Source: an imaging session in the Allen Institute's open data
# A motor cortex neuron whose mid-trial burst tracks the last trial's outcome

For sixteen minutes, one neuron in a mouse's motor cortex controlled a water spout. The more active the cell, the faster the spout came. Within about ten trials it settled into giving one brief burst per trial, yet overall it was about half as active as it had been beforehand, when its activity earned nothing. A strong guide to whether the burst would come was the outcome of the trial before. Once the task had become hard, a mid-trial burst appeared on 85% of trials after a reward and on 18% of trials after a miss.

The burst was not a solo. Four neighbours rose about a quarter of a second ahead of it, one shadowed it almost exactly, and others followed. Much of this grouping was present before the task began. The session suggests an existing pattern of local activity, released when the animal is in the right state. All measurements come from one session in one mouse, and the mechanisms offered are proposals.

## The circuit and the task

Layer 2/3 of motor cortex is a recurrent network. It combines input from sensory cortex, frontal cortex and thalamus, and drives the deeper layers that send commands to the brainstem and spinal cord. A brain-computer interface makes one of its cells, the conditioned neuron, the direct cause of reward. In a published version of this task, mice raised that neuron's activity within tens of trials while most surrounding cells changed little (Daie and colleagues, 2026, bioRxiv preprint).

Here, 27 hand-picked cells were imaged 58 times a second, 150 µm deep in the primary motor cortex of a water-restricted, 15-week-old male. Their types and the animal's previous training are unknown. Activity is given as the percentage rise in fluorescence, presumably from a calcium indicator, above baseline. A "burst" is an event that at least doubled the cell's brightness. It is "mid-trial" if it began more than a second into a trial and before the spout arrived.

The cells were first watched for 103 seconds with no task, called rest here, although the mouse may have moved. Then came 85 trials. Each began with a tone and allowed 10 seconds to bring the spout 7 mm to the mouth, where a lick released water. The spout withdrew three seconds after the trial ended, just before the next tone. After a reward, but not after a miss, it first waited for the neuron to be quiet for 0.2 seconds.

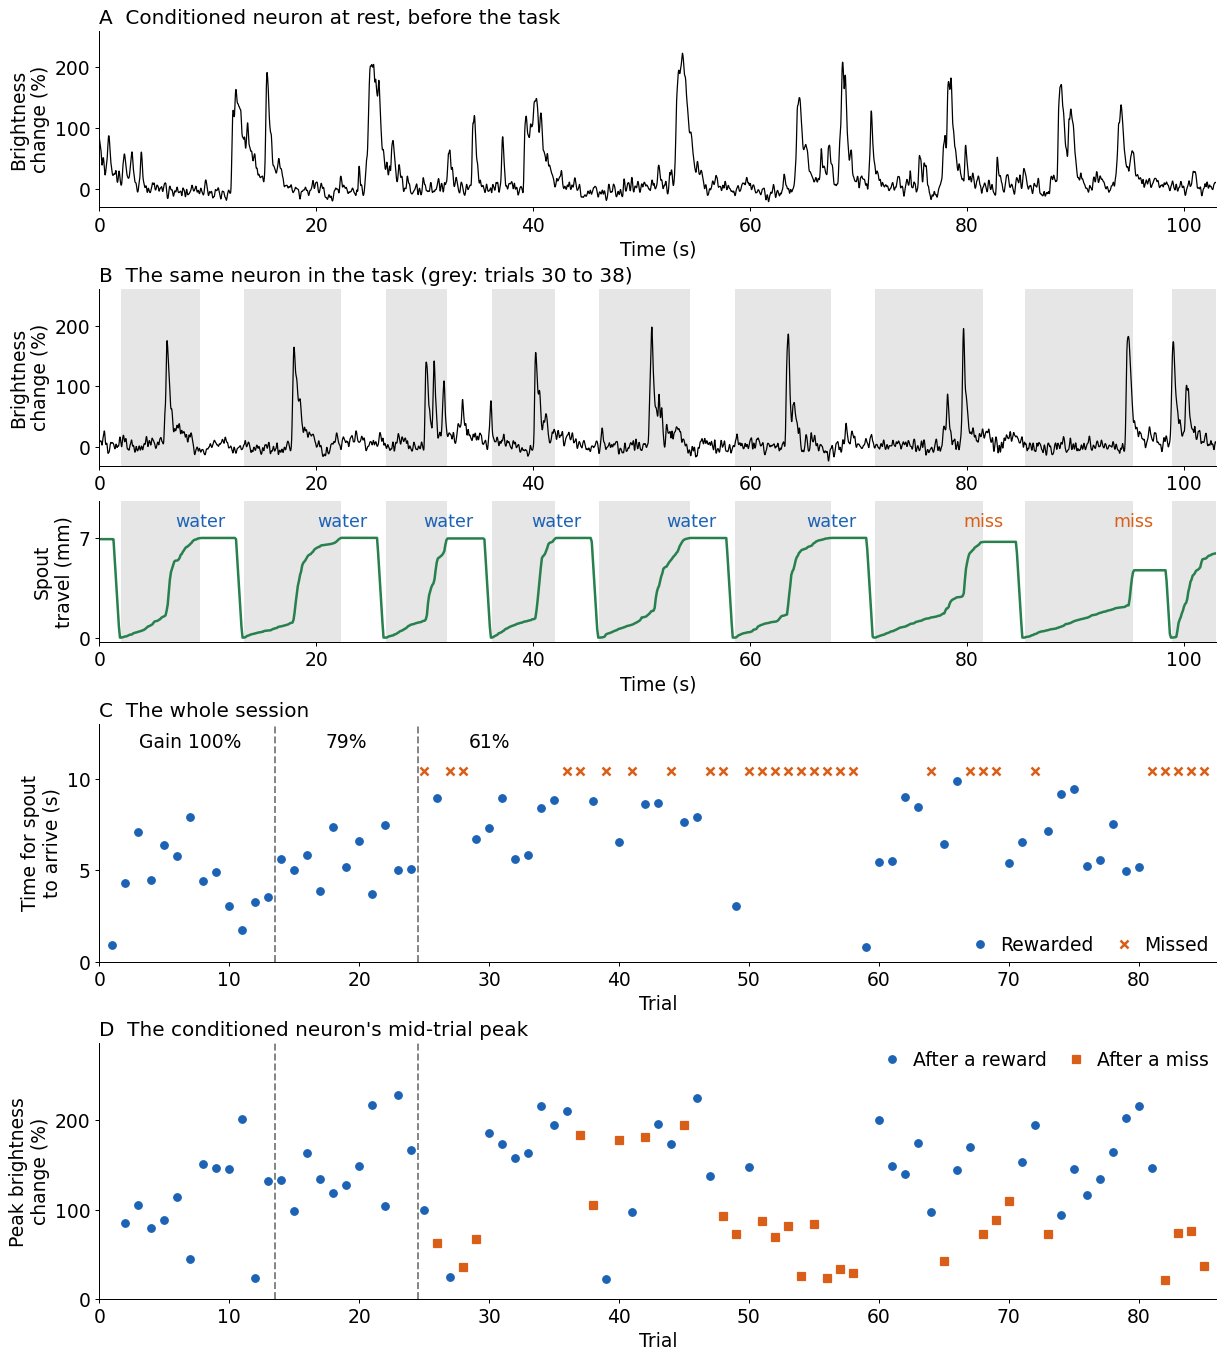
The gain, meaning spout speed for a given activity, was cut twice: to 79% of its starting value at trial 14 and to 61% at trial 25. The mouse won all of the first 24 trials and 32 of the remaining 61 (panel C).

The spout moved in two ways (panel B). A burst threw it forward about 3.4 mm, half the journey. Between events it crept, because even baseline flicker in the signal counted as drive, and roughly half of this creep came from measurement noise. At the first gain the creep ran at about 0.85 mm per second, enough to win unaided. At the last it ran at 0.42 mm per second and the bursts became decisive. Trials containing one then succeeded 30 times out of 40, and trials without one succeeded 2 times out of 21.

## The burst grew over the first trials

The conditioned neuron gave a mid-trial burst on 2 of the first 7 trials and on 15 of the next 17. Its median mid-trial peak rose from 87% to 145% (panel D above). The upward trend over these 24 trials (p = 0.007) was the most consistent among the 27 cells. This resembles the fast, selective learning of the published task, although a mouse warming to a familiar job could look the same.

Mid-trial bursts grew a little more after the last cut in gain, from 146% to 168% (p = 0.05), but mean activity during trials did not rise over the session. One obstacle may have been delay. In the published task, most spout movement came in the last second before reward. Here that second held about a tenth of the journey, and water followed the burst by a median of 2.4 seconds.

## After a reward, mid-trial events were twice as large

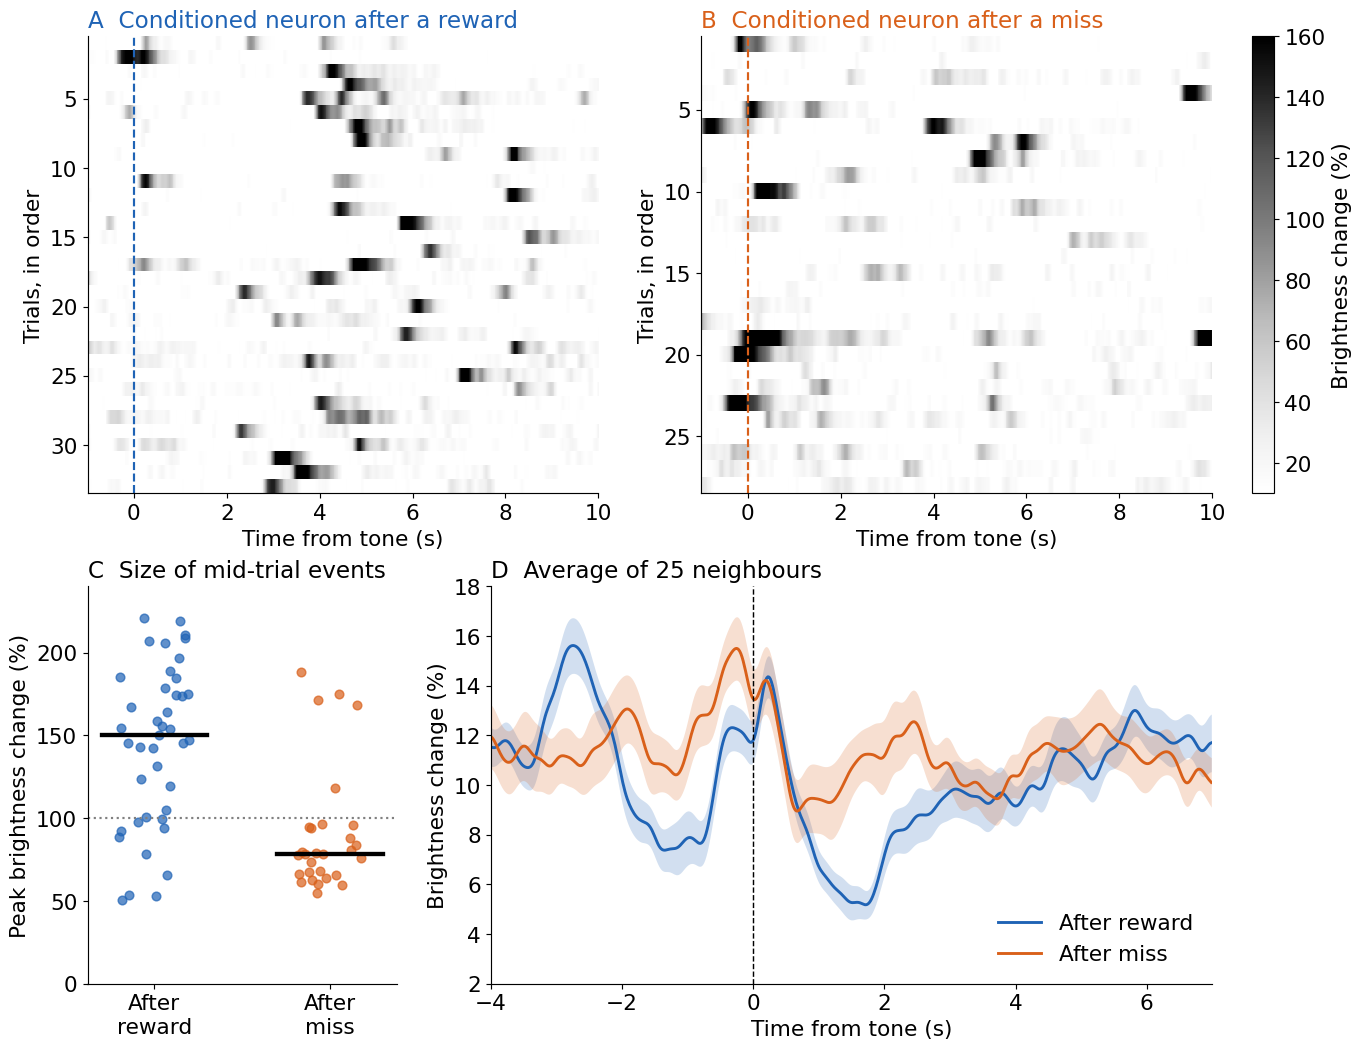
At the lowest gain, the conditioned neuron gave a mid-trial burst on 28 of 33 trials that followed a reward, and on 5 of 28 that followed a miss (panels A and B). Counting all mid-trial events above 50%, it was active about equally often: 10 times a minute after rewards and 8 after misses. What changed was size. The median event reached 150% after a reward and 79% after a miss (panel C).

Fatigue is an unlikely cause, since the cell had gone longer without a burst when a trial followed a miss. Slow swings, perhaps in engagement, explain more, because good and bad trials came in runs. Shuffling outcomes within groups of five trials preserves those runs and reproduces 38 of the 67 percentage points of difference. The real effect still exceeded the shuffled one (p = 0.003). It also survived leaving out the longest run of misses, at 85% against 25%.

Was it the water that mattered, or does one burst simply predict another? A reward won without a mid-trial burst was followed by one 5 times out of 7. A mid-trial burst that earned nothing was followed by one 2 times out of 8. These counts lean towards water but are too small to settle the matter (p = 0.13).

Failure did not weaken the cell overall. Its three largest bursts of the task all came in the pause after a miss. It burst as the spout withdrew or the tone sounded on 6 of 28 trials after a miss, and the mouse won all six. It did so on 2 of 33 trials after a reward, when the rig's wait for quiet may have removed some. From withdrawal to eight seconds into the trial, mean activity was 13% after either outcome. Success also differed less than the mid-trial burst did: 64% of trials were won after a reward and 39% after a miss (p = 0.07).

The mid-trial difference reached beyond this one cell. Four early cells, which normally lead the burst, rose by 25% ahead of its events after a reward but by only 5% after a miss. They still surged at other moments, but a burst accompanied 23 of their 50 surges after rewards and only 2 of 32 after misses. Recent reward may set how readily activity spreads through this group, or which movement the mouse makes.

## Reward left the neighbours quieter

After a reward the neighbouring cells brightened briefly and then sank into a lull (panel D above). Two to three seconds after the water, their average activity was 8%, against 11% at the same point after a miss.

The spout's withdrawal and the tone interrupted the lull, but it returned. One to two seconds into the new trial, the neighbours averaged 6% after a reward and 10% after a miss (p = 0.002). About a quarter of that gap came from trials that opened with a burst. By four to six seconds, when the mid-trial burst typically came, the difference was gone. The last outcome therefore marked the local network for about six seconds, across the boundary between trials.

The lull may be the neural side of a mouse that sits still and waits after drinking, and fidgets after failing. A movement launched from stillness could recruit the conditioned neuron more strongly. This is a guess, since no measure of pupil or limb movement was available. Among trials with the same preceding outcome, the lull's depth did not predict a burst.

## For two minutes the bursts stopped

If bursts bring rewards and rewards favour bursts, failure can sustain itself. From trial 50 the mouse missed nine times in a row. The conditioned neuron went 116 seconds without a burst, when its next longest gap between bursts was 33 seconds.

The rest of the circuit had not shut down. The two cells that answered the tone kept answering it, with a rise of 10% compared with 15% after rewards. One of the early cells became far busier. It produced 3 events a minute during the first 24 trials, 7 over the next 26, and 23 during the lapse, close to its rate of 25 at rest. Afterwards it fell back to 11, so steady drift cannot account for the peak.

The lapse ended abruptly. As the spout withdrew before trial 59, the conditioned neuron gave one of its largest bursts, 241%. The spout arrived in 0.8 seconds, and the mouse won five trials running.

Mice in sensory tasks are known to switch between engaged and disengaged states that last minutes and track arousal (Hulsey and colleagues, 2024, Cell Reports). This single episode looks like such a switch, with the busy neighbour returning to its off-task habits.

## The burst came later when the spout crept more slowly

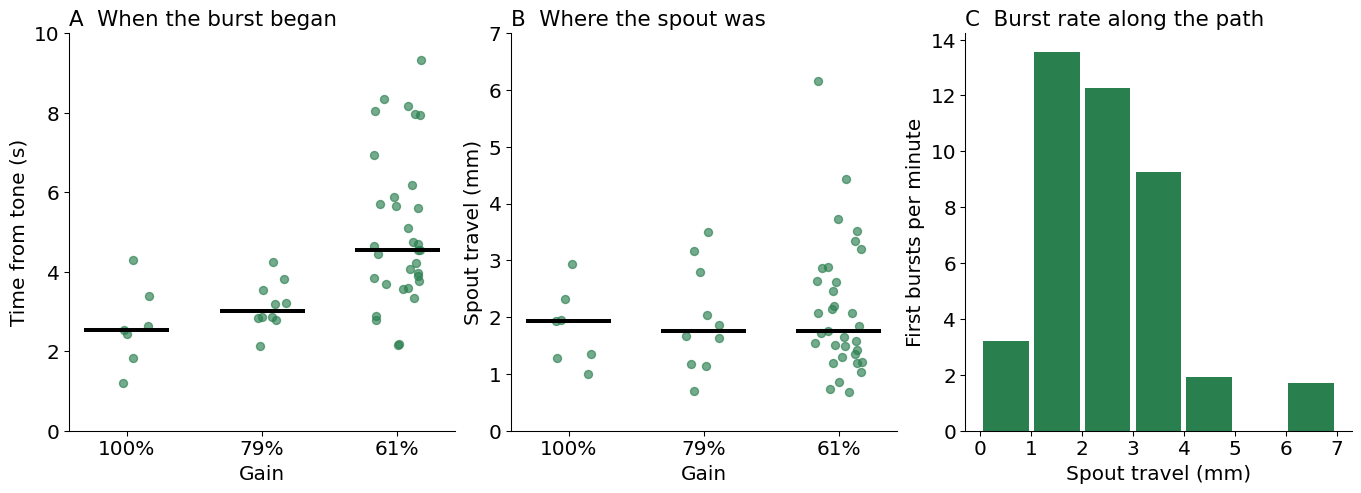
The mid-trial burst came seconds after the tone, at a median of 2.5, 3.0 and 4.6 seconds across the three gains (panel A). Easy trials often ended before a late burst could occur, which exaggerates this trend. Allowing for that, half of the trials that followed a reward had a burst by about 3.3 seconds at both higher gains and by 4.7 seconds at the lowest. A clear delay appeared only after the last cut.

The spout's position at that moment hardly changed. It had travelled a median of 1.9, 1.8 and 1.8 mm at the three gains (panel B). Of the 50 trials with a mid-trial burst, 37 had their first with the spout between 1 and 3 mm along its path. First bursts occurred at 3 a minute before that zone, 13 within it, 9 over the next millimetre and 1 beyond (panel C).

The neuron may therefore be responding, directly or through a movement, to the object it controls. In the published task, a pole on the spout lets the mouse follow its approach by whisker. If this rig was similar, the creep could carry the spout to where the mouse first feels it. Touch would then trigger the burst, and the burst would pull the spout closer.

The evidence is suggestive only. Position predicted bursts on held-out trials better than elapsed time did, but not decisively. Positions were as scattered as delays, and late bursts tended to find the spout farther along, which a strict trigger point would not produce. The gain also only ever fell, so its effect is entangled with time in the session.

## The burst sat in the middle of a local sequence

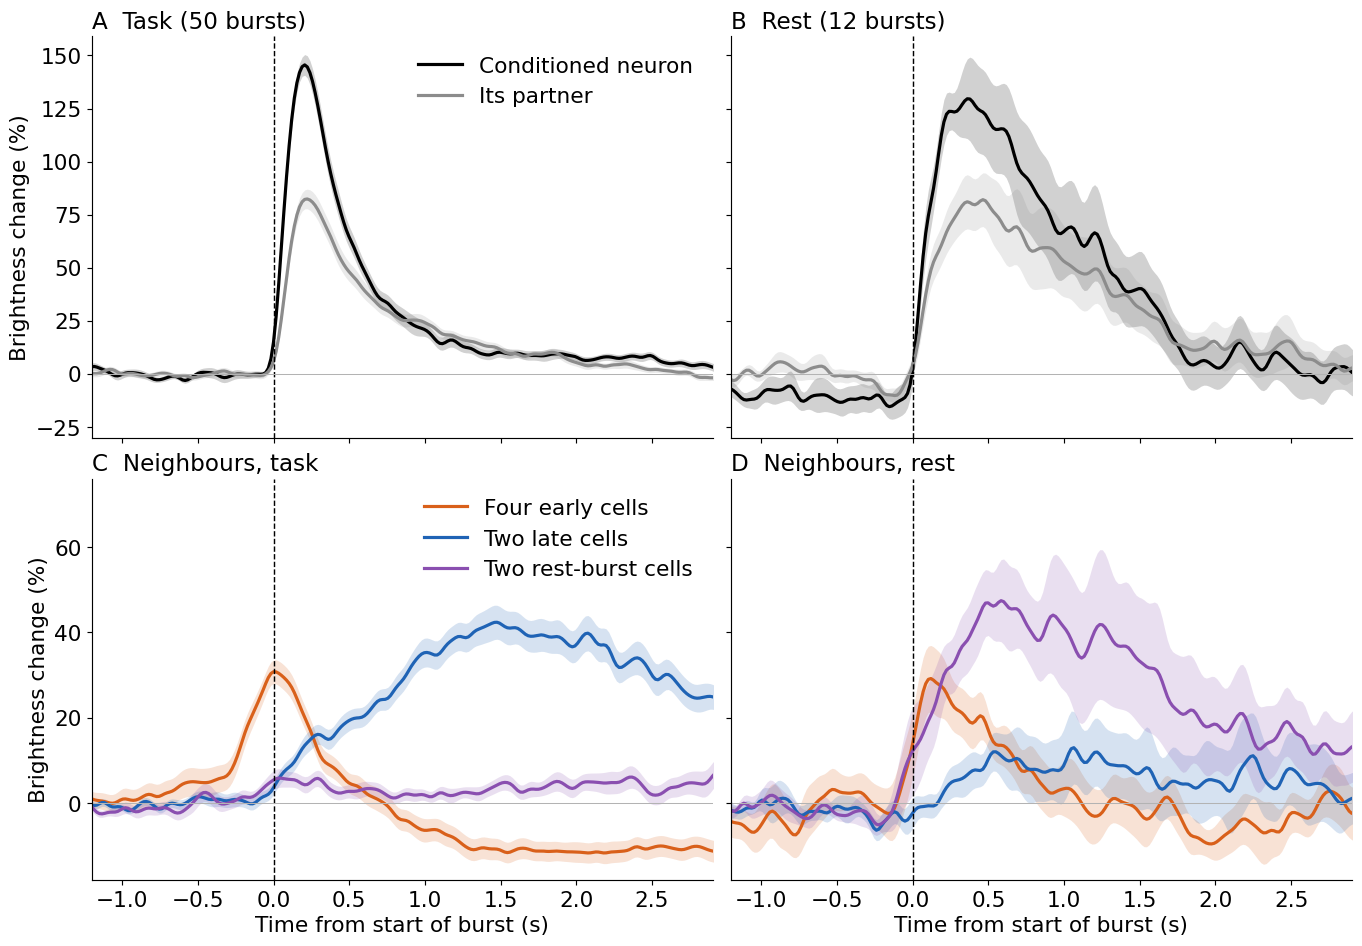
Sixteen of the 26 other cells brightened with the mid-trial burst, and one dimmed. The four early cells reached half their peak 0.18 to 0.29 seconds before the conditioned neuron did, and were already near their maximum as it began its own 0.2-second rise (panel C). Just before onset, the neighbours distinguished an imminent burst from other waiting moments in held-out trials with a score of 0.77, where 0.5 is chance and 1 is perfect.

The early cells did not guarantee a burst. Of 81 occasions in the whole task on which they jointly reached the level typical of one, only 29 came with a burst. This fits a cell with a high threshold that turns a gradual rise in shared input into a sudden output. Timing alone cannot show that the early cells connect to it.

One partner copied the conditioned neuron closely (panel A). Their correlation was 0.77, against 0.11 for a typical pair. The partner joined 64 of the 72 bursts in the task and rose within about one image frame of them. It stayed nearly flat during six bursts, one of them very large, which suggests a second cell with common input. But it never gave a large event alone, so it could be a branch of the same cell.

Two late cells peaked 1.5 to 1.8 seconds after burst onset, around the time of the first lick, which came at a median of 1.7 seconds. They rose just as much when the tongue had not yet touched the spout, so they may reflect the spout's approach, preparation to drink or licks that fell short.

The conditioned neuron itself stayed out of drinking. None of its bursts began during a licking bout. Only one began in the pauses after rewards, where chance would place 14.

## The neuron was more active at rest

At rest, the conditioned neuron burst 7.0 times a minute, against 4.4 in the task. Resting bursts were of similar height but broader, lasting 0.62 seconds at half height against 0.38. Mean activity was 25% at rest and 12% in the task, and no equally long stretch of the task exceeded 18%. Replayed through the interface at the lowest gain, this short sample of resting activity won about 93% of simulated trials. The mouse won 52%.

The task did organise the bursts in time, but this brought no measurable profit. Sliding the task activity to random times relative to the tones yielded 30 simulated wins on average, the same as with its true timing. Trials filled most of the session, so a burst at almost any moment was useful.

The groupings of cells largely predated that day's trials, although earlier training could have shaped them. The pattern of pairwise correlations among the neighbours matched between rest and task at 0.78, close to the 0.84 between parts of the task itself. The pattern of cells recruited by a burst matched at 0.75. The partner was, if anything, more tightly coupled at rest, at 0.89.

The edges of the sequence did differ (panels C and D above). At rest the early cells led by only about 0.1 seconds. The late cells rose by 7%, against 39% in the task. Two other cells rose by 40% after resting bursts and by only 3% after mid-trial bursts. A reasonable guess is that a fixed core of cells takes part in different actions in the two settings.

These comparisons rest on 12 resting bursts. The published task also picks lively cells for conditioning, and such a choice here would exaggerate the later decline.

## Few cells answered the tone, and six followed almost nothing

Only two of the 27 cells responded reliably to the tone, starting within about 50 milliseconds. Both were among the four early cells. Seven cells responded to the spout's withdrawal, including these two, so the spout's stopping and restarting around the tone may contribute. The conditioned neuron's response to the tone was small and unreliable, a trait the published task selects for.

Tone, spout position, licking and reward together predicted a median of 11% of a cell's fluctuations in held-out data, and 32% at best. For six cells they predicted less than 5%. These were not all dead or empty spots: one was vigorously active, and three others gave rare transients reaching 80 to 95%. They may serve movements that went unmeasured.

Licking shifted the brain by about 6 µm, and 17 cells dimmed as bouts began. Some of that dimming is probably mechanical, so it should not be read as inhibition. Motion may also colour the late cells' signals. It is unlikely to explain the bursts: sampled once a second, the brain's average shift during them was about 0.5 µm, and motion explained under 1% of the conditioned neuron's variation. Stray light from surrounding tissue could contribute to the weakest shared responses and to the lull.

## What the session suggests

This neuron could already produce more activity than the task required. Its mid-trial burst grew within minutes. After that, performance depended largely on whether a burst was released on a given trial, which went with slow swings in state, recent reward and perhaps the feel of the approaching spout. Two experiments would test this reading. Free water after a miss should restore the mid-trial burst on the next trial. Starting the spout 2 mm closer should bring the burst forward by seconds.

